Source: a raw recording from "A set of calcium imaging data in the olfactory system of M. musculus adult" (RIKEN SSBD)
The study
In vivo two-photon GCaMP imaging of the adult mouse olfactory system, from sensory neurons and their axon terminals in glomeruli to mitral/tufted cells. The collection compares activity during nasal airflow (natural breathing, artificial sniffing or continuous flow) and during odors at several dilutions.

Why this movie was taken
It is one odor trial of many. A tracheotomized mouse, with artificial sniffing (inferred, one cycle per 0.6 s), receives butyric acid 1:100 (inferred from the file label) for 12 s. GCaMP3, brighter when calcium rises, is in mitral/tufted cells, probably dendrites in glomeruli (inferred). Both panels show the same 473 x 24 µm strip, 0.66 µm per pixel. Top: gray fluorescence. Bottom: dF/F against the 48-53 s mean, blurred: black no change, red +30%, yellow +80%, white +150% or more, blue -25%, cyan -50%. The 257 frames, 0.109 s apart, each average 3 scans and cover 48.0-75.8 s of 81 s. Onset at about 55 s is inferred, not recorded. There is no breathing trace and no motion, bleaching or detector-offset correction.

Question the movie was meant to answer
Does calcium in the strip change around the odor exposure, and if so where, when and in which direction, and is there any relation to the sniff cycle?

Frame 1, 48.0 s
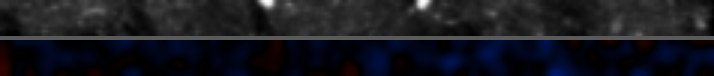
Mitral and tufted cells are the output neurons of the olfactory bulb, and this strip probably cuts through their apical dendritic tufts in several neighbouring glomeruli. In each glomerulus, axons of sensory neurons expressing one odorant receptor release glutamate onto the tufts, while periglomerular and short-axon cells inhibit or gate that input. Sensory neurons also respond to airflow itself, so in other work sniffing alone can pace mitral/tufted activity. Here a tracheotomy separates nasal airflow from the animal's breathing, and a pump probably draws air about every 0.6 s; butyric acid should arrive near 55 s. Depolarization opens calcium channels and NMDA receptors, brightening GCaMP3, whereas inhibition can dim it only where resting calcium is already raised.

The cells are now in their pre-odor state. GCaMP3 gives a dim, grainy neuropil with fine bright points, probably dendrites, and darker gaps that may be vessels or unlabelled cells. Two compact, very bright spots could be strongly expressing or calcium-loaded somata or processes; brightness alone does not show firing. The dF/F map holds only weak, scattered deviations, mostly slightly below baseline, so no glomerulus-sized group is clearly active. One frame cannot separate sniff-locked modulation from noise.

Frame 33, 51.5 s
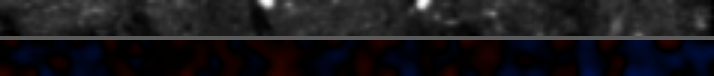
Each draw of air probably already excites some of these glomeruli before any odor. Tufts at the end beyond the first spot, past a dark gap, and those beyond the second spot gain and lose calcium about every 0.6 s, six times by 51.5 s, with swings of roughly 8-10%. Tufts before the first spot and between the spots move by only 2-3%. The period matches the inferred artificial sniff, and the two responsive territories crest nearly together, as a shared peripheral drive predicts. In other work artificial sniffing or steady airflow excited sensory axons in about half of all glomeruli, with receptor-specific strength (PMC13116878), so these two territories may simply carry more mechanosensitive input.

The tissue keeps its lateral position to within about 0.3 µm without a 0.6 s rhythm, so sideways motion does not make the pulses. A rhythmic focus change is not excluded, but it should not spare the tufts in between.

Near 50.7-50.9 s a pulse is joined by a slower rise, about 8% at the opposite end and 5% before the first spot, perhaps a spontaneous burst. By 51.5 s the strip is near baseline again.

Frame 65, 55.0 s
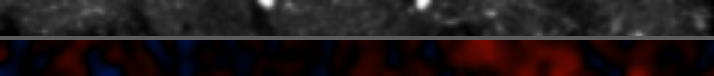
The rise beyond the second spot at 55.0 s is probably another airflow pulse, not an odor response. It averages about 7%, reaches 11-14% in places, and arrives on the 0.6 s schedule that those tufts and the end beyond the first spot have kept throughout this interval. Pulses of this size also came at 49-51 s. The opposite end, past the second spot's tufts, follows more weakly, with swings of about 4%, and the tufts between the spots barely follow. A glomerulus whose sensory neurons are more sensitive to air movement would behave this way.

A slower change rides under the pulses. Beyond the second spot the mean sinks by about 4-5% between 53.0 and 54.5 s, so the troughs reach 8-9% below baseline, and then recovers. The end beyond the first spot keeps its mean near zero while its pulses continue, peaking at about 7% at 53.1 s. The territories therefore share the rhythm but have separate slow baselines, which argues against a uniform brightness change. A slow wane in local excitation or a small focus drift could lower the mean.

The inferred odor onset is now, but nothing here departs from the airflow rhythm.

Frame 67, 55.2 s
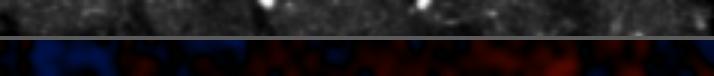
The airflow pulse beyond the second spot is now ebbing, with no odor response yet. Mean calcium there stays near 7% at 55.1 s and falls to about 3% by 55.2 s, while the end beyond the first spot drops from about baseline to 3% below, with patches near -6%. Both are entering the trough expected half a cycle after the 55.0 s crest. Each draw of air probably ends its glutamate release quickly, and the tufts clear calcium before the next.

The fall is not too fast for the indicator. GCaMP3 fluorescence decayed in about 0.22 s in beating heart cells (PMC4630588), so losing half of a small transient in 0.1-0.2 s is plausible, and the strip does not shift sideways. The change is only a few percent, so noise contributes to the patch-by-patch pattern.

An odor response should break this rhythm by rising from the trough to well above the usual 8% pulse. The dips at the end beyond the first spot repeat each cycle, so they do not indicate odor-driven inhibition.

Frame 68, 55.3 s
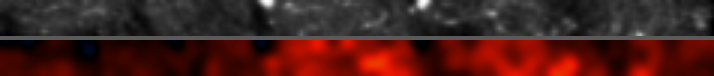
The mitral/tufted dendrites now take up calcium abruptly in at least two neighbouring territories, probably because the first effective sniff of butyric acid has made sensory axons release glutamate. Within one frame, the neuropil between the two bright spots goes from near baseline to about 20-35%, and the tufts beyond the second spot rise to a similar level. Each territory spans roughly 100 µm, about a glomerulus, with little change at the border between them. At this frame rate they rise together, which fits shared sensory drive better than spread from one to the other.

The region before the first spot moves only from slightly below baseline to about 5-10% above it; this could be weak input, out-of-focus light or a small whole-field shift. The spots themselves barely change, which argues against a large focus shift.

The size and breadth exceed earlier fluctuations, but the response must persist to confirm an odor effect. Since odor onset is itself inferred, its timing is not independent proof.

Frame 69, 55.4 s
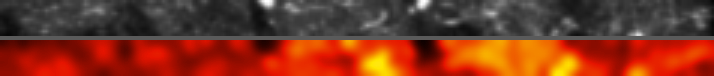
The mitral/tufted tufts keep loading calcium, and recruitment now reaches nearly the whole strip, as expected if sensory axons are still releasing glutamate and GCaMP3 is catching up. The territory between the two bright spots climbs to about 35-50%, and the one beyond the second spot to about 50-60%, with small foci near 80% where the rise was already strongest at 55.3 s. These foci may be strongly driven dendrites, though low resting fluorescence would also inflate dF/F.

Neuropil before the first spot, barely raised one frame earlier, reaches about 20-30%, so the earlier possibility of no real response there now looks less likely. Its smaller rise could be weaker or later glomerular input, or scattered light from active neighbours; one frame cannot separate these. The bright spots rise by less than 10%, arguing against a general gain change, but not against added background light. The surge began from the trough of the 0.6 s airflow rhythm and is climbing as the next pulse falls due, so it is probably the first odor-laden sniff; it already exceeds the earlier airflow pulses several-fold.

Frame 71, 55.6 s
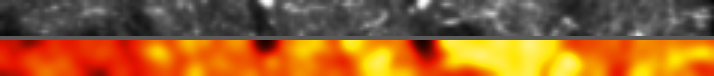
The mitral/tufted tufts go on loading calcium, but the climb is already slowing. Most of the gain comes by 55.5 s, with a smaller step by 55.6 s, as expected if the first glutamate volley is waning. The crest falls when the next airflow pulse was due, about 0.6 s after the one at 55.0 s, so odor seems to have enlarged an existing sniff response rather than started a separate one. At roughly ten times the earlier 8% pulses beyond the second spot, airflow alone is an unlikely cause.

The tufts just beyond the second spot remain the most strongly driven, at roughly 80-110% across about 80 µm, probably one well-tuned glomerulus. Neuropil beside the first spot, on its outer side, climbs from about 20% to 50-55%, nearly catching the territory between the spots (about 55-65%). Light scattered from that neighbour should keep a constant proportion, so these dendrites probably have their own, later input. Yet the dim gap below the first spot also brightens, so out-of-focus light contributes. The two spots change little, by about 10%.

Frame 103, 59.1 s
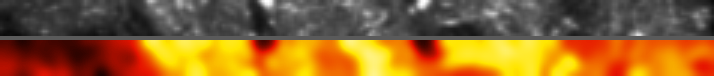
Each sniff now delivers a fresh volley of sensory glutamate, so calcium pulses every 0.6 s on top of a sustained odor response. Beyond the second spot it crests at about 55.6, 56.1, 56.7, 57.3, 57.9, 58.5 and 59.2 s, with swings of roughly 20-30%; tufts between the spots pulse in step by 15-25%. The slowing at 55.6 s was thus the end of one volley, and the next two lifted these tufts to about 80-140% in places. Tufts before the first spot build more smoothly to about 100% by 56.8 s, with smaller ripples, perhaps because slower synaptic or recurrent drive dominates there.

The glomeruli also separate by time course, as expected if each has its own receptor input and local inhibition. Tufts at the end beyond the dark gap swing between about 27% and 38% until 56.8 s, then sink to 9-20%, while most others keep 60-100% at 59.1 s. The border at the gap argues against widespread scattered light. Tufts at the opposite end peak near 90% at 56.7-57.4 s and fall to about 50%.

Receptor adaptation, presynaptic inhibition or lateral inhibition could cause these declines. No dip below baseline shows suppression.

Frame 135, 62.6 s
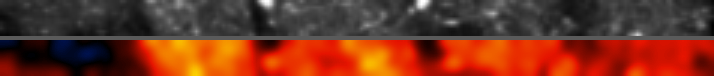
The driven mitral/tufted tufts lose calcium over seconds while still pulsing with every sniff, so sensory drive is probably weakening but not stopping. Averaged over a sniff, tufts beyond the second spot go from about 70% near 59 s to 55% near 61 s and 48% by 62.5 s; those before the first spot hold longer, from about 75% to 70% and then 50%. Swings beyond the second spot stay near 25%, with crests still above 60% at 62.1 s, so the lower level at 62.6 s is partly a trough between sniffs. Receptor adaptation or presynaptic inhibition of sensory terminals could lower the mean, and the staggered timing favours glomerulus-specific control.

At the opposite end one pulse is outsized: calcium doubles from about 26% to 59% between 60.7 and 61.0 s, then falls back within 0.4 s without a tissue shift. It may be a local burst added to a sniff volley.

The tufts beyond the dark gap sink towards baseline, averaging about 4% by 62 s. Patches dip slightly below it only in the sniff troughs and recover at the next crest, so they do not show lasting inhibition.

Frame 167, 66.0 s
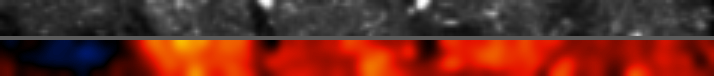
The mitral/tufted tufts have settled into a weaker response refreshed by each sniff, as expected if odor input now roughly balances adaptation and local inhibition. Beyond the second spot calcium swings between about 35% and 60% every 0.6 s, and the mean falls only slightly, from about 48% to 43%; 66.0 s is a trough, near 32%. Tufts before the first spot hold a mean near 50%. Between the spots, much of the neuropil sinks from about 36% to 26%, while a patch nearer the second spot stays stronger, near 42%, and pulses harder. That contrast could reflect unequal drive among dendrites or two glomeruli. No strip-wide collapse occurs, so the odor has probably not yet ended.

At the end beyond the dark gap, the tufts also pulse, with crests of about 5-8% and troughs near baseline or slightly below. The central dendrites dip to a few percent below baseline in the troughs but return above it at most crests. This is continuing excitation by airflow or odor around an almost baseline mean, not a steady inhibition, although weak inhibition could be pulling that mean down.

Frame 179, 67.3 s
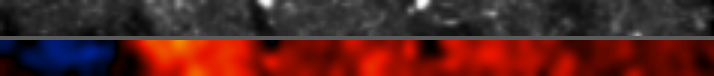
The sniff-paced odor drive delivers its last clear volleys and then begins to fail. Beyond the second spot calcium crests at 66.4 s (about 55%) and 67.0 s (about 50%), with troughs near 30% at 66.1 and 66.7 s; by 67.3 s it has dropped through the usual trough level to about 20% and is still falling. Some twenty pulses have now followed the 0.6 s period since the response began, so sniff pacing is well supported even without a breathing trace. No lateral movement follows the rhythm, and falls of this speed suit GCaMP3.

The glomeruli keep different phases. Averaged over the odor cycles, tufts between the spots crest about 50 ms before those beyond the second spot and 70-100 ms before those before the first spot and at the opposite end. Diverse inhalation-linked timing also occurs among mitral/tufted cells in other work (PMC6597857), through different sensory input and local inhibition.

Tufts before the first spot swell most at 66.5 s. Those beyond the dark gap hover at baseline until 67.1 s, then slip to about 5% below as the volleys weaken.

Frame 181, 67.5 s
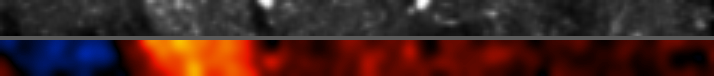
Most glomeruli now lose their odor drive, while one still responds. Beyond the second spot calcium falls from about 21% to 9%, and between the spots from about 16-24% to 9-14%, although another sniff pulse was due. Halving in 0.2 s without tissue displacement suits GCaMP3 after sensory glutamate release has stopped, so butyric acid has probably cleared from the receptors that feed these glomeruli.

Tufts before the first spot rise instead from about 35% to 47%, with their borders in place, so a strip-wide brightness change cannot explain both. The rise comes when a sniff volley is expected, so air still carrying odor, or airflow acting on receptors that shut off slowly, may still drive them. Rebound as inhibition from neighbouring glomeruli lifts is possible, but the timing favours a sniff.

The tufts beyond the dark gap sink to about 7% below baseline, continuing a fall that began after 67.1 s. Calcium that drops as the odor response ends suggests that their airflow-driven input or tonic excitation has weakened, or that inhibition outlasts the odor.

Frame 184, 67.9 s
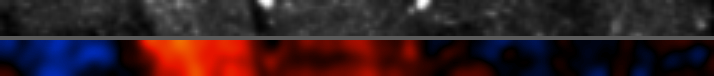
The mitral/tufted tufts beyond the second spot have now lost their odor response, probably because sensory axons stopped releasing odor-driven glutamate. Calcium falls from about 9% to baseline by 67.9 s, with some patches roughly 5% below it, and no new pulse has come since 67.0 s. The slight undershoot is no larger than the pre-odor troughs.

Tufts between the spots hold near 8-16%, with a border at the second spot, so they probably belong to a separate glomerulus with slower calcium clearance or longer-lasting input. Tufts before the first spot ease from about 47% to 32%, so the volley that raised them at 67.5 s was brief, which fits a late sniff better than a sustained off response.

The end beyond the dark gap deepens to about 9% below baseline, with its central dendrites at 11-12%, across nearly 60 µm. It crossed from baseline to this level in about 0.7 s, as the odor response of its neighbours ended. Bleaching would not wait for that moment; loss of tonic, airflow-driven excitation or inhibition recruited by the odor fits better.

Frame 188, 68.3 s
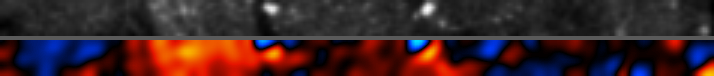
The bulb itself shifts by about 5 µm, so most of the sudden change at 68.2-68.3 s is not neural activity. Both bright spots and smaller points of the neuropil move the same way together, and each spot leaves an apparent loss where it was and a gain where it now lies. Brain movement from a breath, swallow or body movement is likely; under tracheotomy, the animal's own breathing need not follow the artificial sniff.

Just before the shift, mitral/tufted tufts before the first spot regain calcium, from about 32% at 67.9 s to nearly 40% at 68.1 s. That is roughly one sniff after their rise at 67.5 s, so this glomerulus probably still receives airflow-paced excitation, perhaps because odor lingers at its receptors or sister cells prolong the drive. Its level during the shift cannot be trusted.

The tufts beyond the second spot stay around baseline and those between the spots ease to about 5-10%. The end beyond the dark gap was 9% below baseline before the movement; its apparent partial recovery during the shift is probably mechanical.

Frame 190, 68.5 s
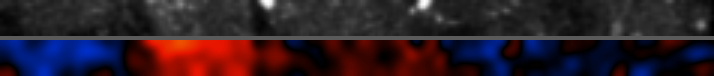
The bulb springs back to within about 0.7 µm of its earlier position within about 0.2 s, so the movement was a brief twitch or breath rather than a lasting displacement. Both bright spots and the small neuropil points return together, and the paired losses and gains at each spot fade almost completely. This confirms that those changes were mechanical and makes the underlying calcium readable again.

Tufts before the first spot now average about 25%, below the nearly 40% at 68.1 s, so they are clearing calcium as residual drive fades; the higher values during the twitch were partly artifact. Tufts between the spots are down to about 3-7%.

Those beyond the second spot lie about 4% below baseline. The end beyond the dark gap is again about 10% below, across some 70 µm, the level it had already reached before the twitch. A residual focus change therefore did not create that dip, and its onset at the end of odor speaks against bleaching. Reduced airflow-driven excitation or lingering inhibition of these tufts is more likely.

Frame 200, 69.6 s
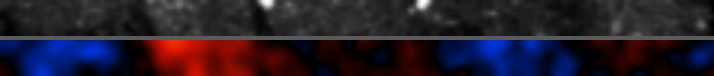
The mitral/tufted tufts just beyond the second spot are probably entering a post-odor calcium undershoot. Their mean sinks from about 2% to 9% below baseline by 69.6 s, with parts near 15%, as these dendrites lose more than the odor response itself. They also pulsed with airflow before the odor, as did the end beyond the dark gap, which stays about 10% below baseline. Weakened airflow input after receptor adaptation, lingering periglomerular or presynaptic inhibition, or an afterhyperpolarization could lower tonic calcium in such glomeruli. Tufts between the spots, which scarcely followed airflow, settle at 1-2% above baseline instead, which argues against general bleaching.

Tufts at the opposite end rise to about 6-9% between 68.7 and 69.4 s, then fade; this looks like a spontaneous burst confined to that territory.

Tufts before the first spot clear calcium slowly, averaging near 20% at 69.6 s, with crests at 68.7 s (about 30%) and 69.3 s (about 24%). These keep the sniff schedule, and the tissue stays within a few tenths of a micrometre, so continuing airflow-paced drive is more likely than motion.

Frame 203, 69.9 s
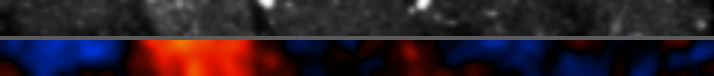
The mitral/tufted tufts before the first spot reload calcium instead of continuing to clear it, so this glomerulus still receives, or generates, excitation about 2.5 s after the odor drive ended. Their signal climbs at each frame, from about 19% to 33% by 69.9 s, within steady borders and with both bright spots in place. Odor lingering in the mucus, renewed airflow-driven input or recurrent excitation among sister cells could drive this.

Following crests at 68.7 and 69.3 s, the rise arrives when the next sniff is due. Beyond the second spot, the dip shrinks at the same time from about 9% to 4% below baseline. Airflow probably still lifts those tufts a little each cycle while their mean stays reduced, so the shallower dip need not mean recovery.

The burst at the opposite end is over, and calcium there goes from about 2% above to 2% below baseline. The end beyond the dark gap stays about 9-11% below. With tufts between the spots at baseline, the four territories do not share one brightness change, which argues against tissue motion.

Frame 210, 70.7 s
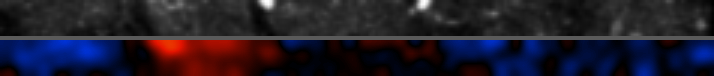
The mitral/tufted tufts before the first spot reach the end of their reload near 69.9 s and clear calcium again, so that late excitation was a brief burst rather than renewed sustained drive. Their signal falls from about 33% to 21% by 70.4 s, gains slightly to 24% at 70.5 s, then sinks to about 15%. Dendrites nearest the dark gap stay somewhat higher, perhaps because they receive stronger residual input.

The small rise at 70.5 s comes on the sniff schedule, 0.6 s after the burst. Tufts beyond the second spot and beyond the dark gap ease by 2% at about the same moment. Although each change is tiny, their shared timing suggests that airflow still reaches several glomeruli, more weakly than before the odor.

The end beyond the dark gap stays about 10% below baseline without deepening, and shallower dips of about 3-7% run from beyond the second spot into the opposite end. Tufts between the spots remain at baseline. A step that holds steady on one side while a neighbour stays at zero fits reduced tonic excitation or lasting inhibition better than progressive bleaching; slight focus change could add to the shallow dips.

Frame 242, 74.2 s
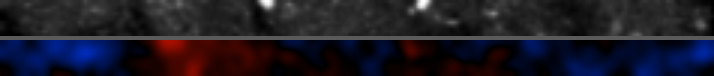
The mitral/tufted tufts before the first spot have another late bout of excitation almost 6 s after the odor drive ended, so the burst near 69.9 s was not the last. They first clear calcium to about 6% by 71.8 s, then reload to about 17% at 72.1-72.4 s and 23% at 72.9 s, and fall to about 9% by 74.2 s. The steady borders, unmoved spots and lack of a matching slow rise beyond the dark gap favour activity confined to one glomerulus. Lingering odor, airflow-driven input or bursting external tufted cells that excite their glomerular partners could cause it. The bout is built from crests about one sniff apart, so its envelope is slow but sniffs probably trigger its parts.

The end beyond the dark gap remains about 9% below baseline, so its dip persists without deepening. Beyond the second spot calcium swings with the sniff between about 9% below and nearly baseline; its values of 1-2% below at 74.1-74.2 s are a crest, not a recovery. The mean there stays about 6% below, while tufts between the spots remain at baseline, so tonic drive seems reduced only in some glomeruli.

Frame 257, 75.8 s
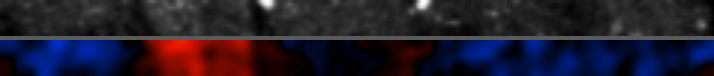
The mitral/tufted tufts before the first spot remain intermittently active more than 8 s after the odor drive ended, in time with the sniff. Their mean calcium rises from about 6% at 74.5 s to 14% at 74.7 s, drops to 5-6% by 74.9-75.0 s, reaches 10% at 75.3 s, dips at 75.6 s and climbs to about 18% at 75.8 s, within steady borders. Crests near the expected sniff times suit airflow-driven glutamate release, perhaps with lingering odor. Falls of this speed are compatible with GCaMP3. The last rise has no later frame to show its peak.

Beyond the second spot and beyond the dark gap, calcium also eases upward by a few percent at about 74.7 and 75.3-75.4 s and then sinks again. The shared timing fits a common airflow drive; the swings are only about half, or less, of those before the odor. Their means stay about 7% and 9% below baseline. Tufts between the spots lie within about 1% of it, so general bleaching does not explain the deeper dips. Weakened airflow input after odor adaptation or lasting local inhibition could, and the movie cannot tell which.

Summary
Sensory axons expressing one odorant receptor converge on a glomerulus and release glutamate onto mitral/tufted tufts; local interneurons gate that drive, and GCaMP3 reports the resulting calcium with a short lag. Before odor, tufts beyond the dark gap and beyond the second spot already pulsed by about 8% every 0.6 s, probably because each artificial sniff excites airflow-sensitive sensory neurons. At 55.3 s, half a cycle after the last such crest, calcium rose abruptly, and by 55.4 s almost the whole strip had joined. The strongest tufts reached about 80-140% near 56-57 s, then declined at different rates, probably through adaptation and inhibition, while about twenty sniff pulses rode on the response. After the last volley at 67.0 s, tufts beyond the second spot returned to baseline by 67.9 s and those between the spots over the next second or two. Tufts beyond the dark gap, near baseline by 62 s, fell to 9-10% below it as the odor response ended, and those beyond the second spot later to about 6% below. Tufts before the first spot cleared over several seconds, with late bouts near 69.9 and 72.9 s and a rise at 75.8 s. A twitch displaced the bulb by 5 µm at 68.2-68.3 s.

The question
Calcium clearly changes around the probable odor exposure: upward across the strip from 55.3 s, then, after about 67.1 s, persistent excitation before the first spot, baseline between the spots and lasting decreases beyond the dark gap and beyond the second spot. Three repeat trials of this field show the same pattern. The decreases start within a second or two of odor end and then hold nearly steady, and the tufts between the spots return to baseline, so bleaching is not the main cause.

There is also a clear relation to a 0.6 s rhythm. Beyond the second spot it swings by about 8% before, 27% during and 4% after odor, and it appears in all four trials. Odor onset follows the preceding airflow crest by 0.27-0.32 s in each trial, although its clock time varies by nearly 0.2 s. No lateral movement follows the rhythm; a rhythmic focus change is unlikely, since neighbouring glomeruli differ in amplitude and phase, but is not excluded. The period is the inferred sniff, so without a pump trace its identity remains an inference. Detector offset makes all percentages approximate, and without blank trials odor causation rests on timing.

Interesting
1. Tufts before the first spot outlast their neighbours by at least 8 s, with sniff-timed late bouts. Lingering odor, airflow-driven input or recurrent excitation could sustain them. I am confident of the persistence, which the repeats share, not of its cause. Imaging sensory terminals and mitral/tufted cells together, with odor and airflow stopped separately, would distinguish these.

2. The two territories that pulsed most with airflow before odor are the ones that fall furthest below baseline afterward, and their pulses shrink from about 8% to 3-4%. In other work airflow supports glomerulus-specific resting activity (PMC13116878), so odor may leave their sensory neurons adapted, or recruit lasting inhibition. I am fairly confident of the pattern and not of the mechanism. Stopping airflow before and after odor, imaging sensory terminals and blocking GABA receptors locally would separate adaptation from inhibition.

3. The glomeruli keep different sniff phases during odor: tufts between the spots crest about 40-60 ms before those beyond the second spot and roughly 70-115 ms before those before the first spot and at the opposite end, in the same direction in all four trials. Different sensory latency or feedforward inhibition could set this; confidence in the order is fair, but frames are 0.11 s averages. Faster imaging with pump pressure recorded, at several sniff rates, would test whether the phase is fixed.

